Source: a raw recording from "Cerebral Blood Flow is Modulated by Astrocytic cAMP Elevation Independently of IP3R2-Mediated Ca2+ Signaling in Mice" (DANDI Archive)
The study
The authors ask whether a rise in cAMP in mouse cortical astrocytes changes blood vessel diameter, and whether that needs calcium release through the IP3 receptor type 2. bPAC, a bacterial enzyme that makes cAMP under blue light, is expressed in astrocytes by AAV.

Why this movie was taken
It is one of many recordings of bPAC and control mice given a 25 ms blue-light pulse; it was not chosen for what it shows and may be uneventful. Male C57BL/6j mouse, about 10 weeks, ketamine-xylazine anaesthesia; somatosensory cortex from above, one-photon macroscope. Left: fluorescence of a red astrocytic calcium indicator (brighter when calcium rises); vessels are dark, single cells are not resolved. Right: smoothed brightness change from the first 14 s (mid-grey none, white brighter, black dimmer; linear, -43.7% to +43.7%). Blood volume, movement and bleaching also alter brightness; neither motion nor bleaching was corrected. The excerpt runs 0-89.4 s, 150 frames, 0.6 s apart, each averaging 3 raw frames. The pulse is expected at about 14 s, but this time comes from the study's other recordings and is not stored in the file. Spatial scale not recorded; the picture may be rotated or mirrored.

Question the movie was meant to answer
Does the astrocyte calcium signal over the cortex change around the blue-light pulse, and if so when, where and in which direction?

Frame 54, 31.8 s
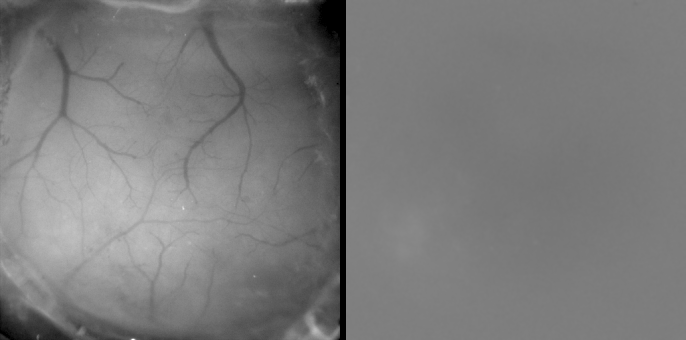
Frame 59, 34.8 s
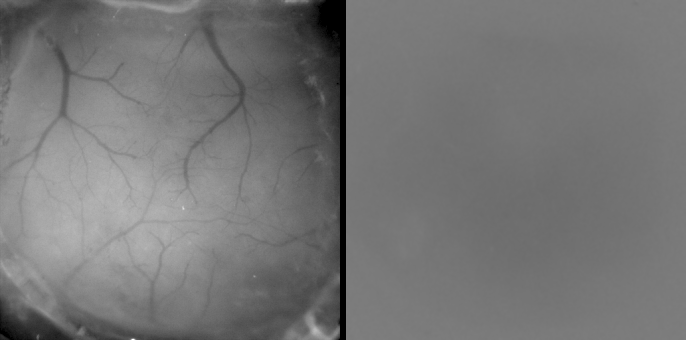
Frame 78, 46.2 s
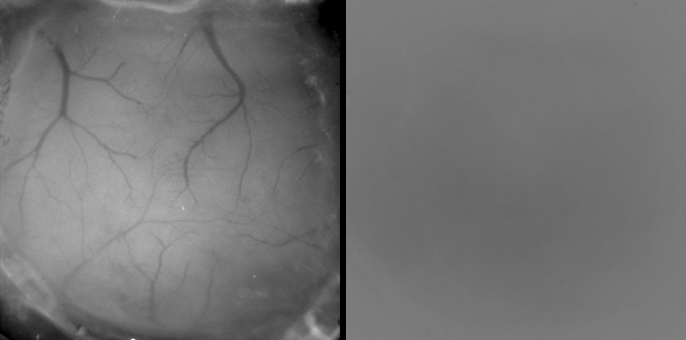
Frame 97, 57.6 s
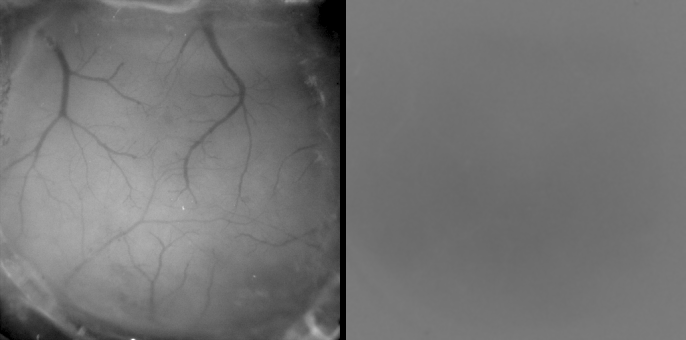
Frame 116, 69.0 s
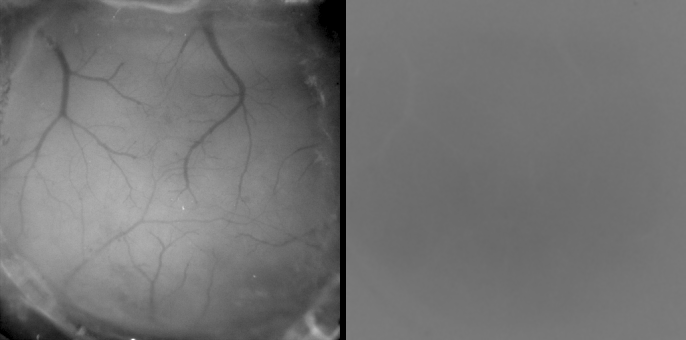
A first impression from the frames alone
A long dimming follows the calcium rise, mirrors its map and partly reverses. Frames: the late decay slides through baseline without a pause, reaches about 8% below it centrally near 43 s, and is still about 7% below at 89.4 s. It is deepest where the rise was largest, and the low-responding wedge stays lighter. The centre-to-margin gap then shrinks by about a third, whereas the notes record it widening slowly in two control mice, so bleaching alone is a poor fit. Inference: calcium held below rest while stores refill or cAMP-enhanced pumping continues, diffuse capillary filling, or a reversible dark state of the indicator in proportion to its earlier excitation or calcium load. The last option was not considered in the notes.

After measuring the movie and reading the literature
A lasting dimming follows the astrocyte calcium surge
After the light-triggered calcium surge in mouse astrocytes (4 of 4 recordings, 3 mice), the calcium signal falls several per cent below its starting level, most where the surge was strongest, and then partly recovers; the movie cannot prove that calcium itself is low.

What is not tested comes first: no calcium-insensitive reference, haemoglobin signal or IP3R2-knockout recording was available, so the cause of this dimming is open.

The dimming itself is real. After light made these astrocytes produce cAMP, their calcium signal rose strongly, then crossed its starting level at 31.2 s in the most affected patch, reached -8.2% at 43.2 s and stood at -7.0% at the end. Its map is almost the negative of the rise map (r = -0.975). The image does not shift and the two panels agree. About 1.4% of the dip is ordinary fading, seen even where the rise extrapolates to zero; the part locked to the response is about 14% of the local rise.

It repeats in 4 of 4 bPAC recordings from three mice, at 14-19% of the rise, and in 0 of 2 controls, which had no rise. The locked part eases in all four, slightly in one. How much is left after a minute is less sure: the difference between strong and weak areas was already drifting before the pulse, and a straight extrapolation leaves -1.62% of -3.05% in this movie and 0.6-1.4% in the others. I therefore claim a dip lasting tens of seconds with partial recovery, and no more.

The first reader was right that bleaching fits poorly. Extra bleaching in the bright state predicts 0.01-0.23% against gaps of 1.5-5.7%.

More blood is the rival that matters most, since the source title links astrocyte cAMP to blood flow and PMC12554215 reports haemodynamic increases. One small vessel reads 5-6% wider during the rise in both recordings of this mouse, but is back near baseline by about 30 s, before the dip is deepest. Pooled vessel widths during the dip change by -1.4 to +0.6%, with a 1% widening detectable, though single vessels in 028 read up to +2.5% late. Vessel cores dim less than their flanks in 3 of 4 movies. Fine texture mirrors the rise, but a simulated smooth shadow does so too, with smaller amplitude. Blood is therefore disfavoured, not excluded.

The remaining readings concern the indicator: calcium below rest, about 43%, or a dim state after heavy calcium binding, about 24%. Both predict a mirrored map. Places with a longer rise did not dip more for their peak, but peak and duration are nearly inseparable.

The source paper could not be opened and may plot this undershoot; no passage I read describes it. The secure result is a repeatable dip in proportion to the preceding surge, worth knowing when baselines are measured after such pulses. That it is calcium remains an inference.

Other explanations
1. More blood in fine vessels caused by astrocyte cAMP, about 26%. For: the source title says astrocytic cAMP modulates cerebral blood flow; PMC12554215 reports haemodynamic increases after astrocyte adenylyl cyclase stimulation; bPAC and indicator expression may overlap; smooth attenuation reproduces much of the fine mirroring. One small vessel near (78,96) reads 5-6% wider in 022 and 5% wider in 021 (same mouse) during the rise, so vessels may react; glare from the bright tissue is an alternative. Against: that width is back near baseline by about 30 s in both, before the dip is deepest. Pooled vessel width from 38 s on changes by -1.4 to -0.3% in 022, 021 and 015 and by +0.3 to +0.6% in 028, where a 1% imposed widening reads 0.98% in the main movie. In 028 single vessels read up to +2.5% wider at 85 s, which goes against a flat statement of no dilation. Vessel cores dim less than flanks in 3 of 4 (022, 021, 015) and equally in 028 (-0.60 and -0.63%). Arterioles and veins were not identified; capillaries are not resolved.
2. Dark state or calcium-dependent photochemistry of the red indicator, about 24%. For: same map; dip per time-integral of the rise is similar across the 4 movies (about 0.018-0.021 per s, inferred). Against: dip/peak is not larger where the rise lasted longer (r = -0.51 to -0.23 early, -0.40 to -0.06 late); weak, because peak and integral correlate at 0.99 or more and slow decay contaminates the early window.
3. Faster ordinary bleaching in the bright state, about 2% as main cause: predicts 0.01-0.23% against observed gaps of 1.5-5.7% (4 of 4).
4. Movement, display scaling or lamp drop, under 5%: checks.
5. Direct effect of the blue pulse on the indicator without bPAC: not seen in 2 of 2 controls, although the pulse is not recorded in the files.

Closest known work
Nearest opened: PMC12554215 (passages): red-light adenylyl cyclase in cortical astrocytes gives haemodynamic increases; same kind of manipulation, supports the blood rival; no calcium undershoot in the passages read. What is left as new is only the response-proportional dimming after the calcium surge. PMC12119086 (passages): haemodynamic occlusion changes calcium-insensitive GFP signals, including decreases; same possible artefact, no astrocyte cAMP. PMC7068654 (passages): resting astrocyte calcium predicts event size; no long undershoot in the passages read. PMC6981284 (passages): astrocyte calcium and cAMP imaged in mice; no undershoot in the passages returned. PMC10487464 (passages): Opto-Gq astrocyte calcium and vessels; no such passage. PMC12462443 and PMC13355343, passages: no match. PMC6181368: jRGECO1a mice, no match for bleaching or switching. PMC9102782 (abstract only): extracellular potassium undershoot after chemical ischaemia, a different ion.

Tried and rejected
A first vessel-width script failed on a library argument and was rewritten, with synthetic widening as positive control. I first took the fine-texture mirroring as strong evidence against blood; the smooth-attenuation simulation showed that it is weak. Separating peak from integral of the rise was inconclusive. Controls have no rise, so slope regression is undefined, and their fine-scale correlations (+0.58 and +0.42) come from near-zero rise maps. In 015 and 028 the drift-corrected end gap is only -0.62 and -0.66%, so I dropped 'still low a minute later' as a headline. The 021 baseline is brighter than 022, but recording order and lamp level are unknown, so nothing is concluded from it.

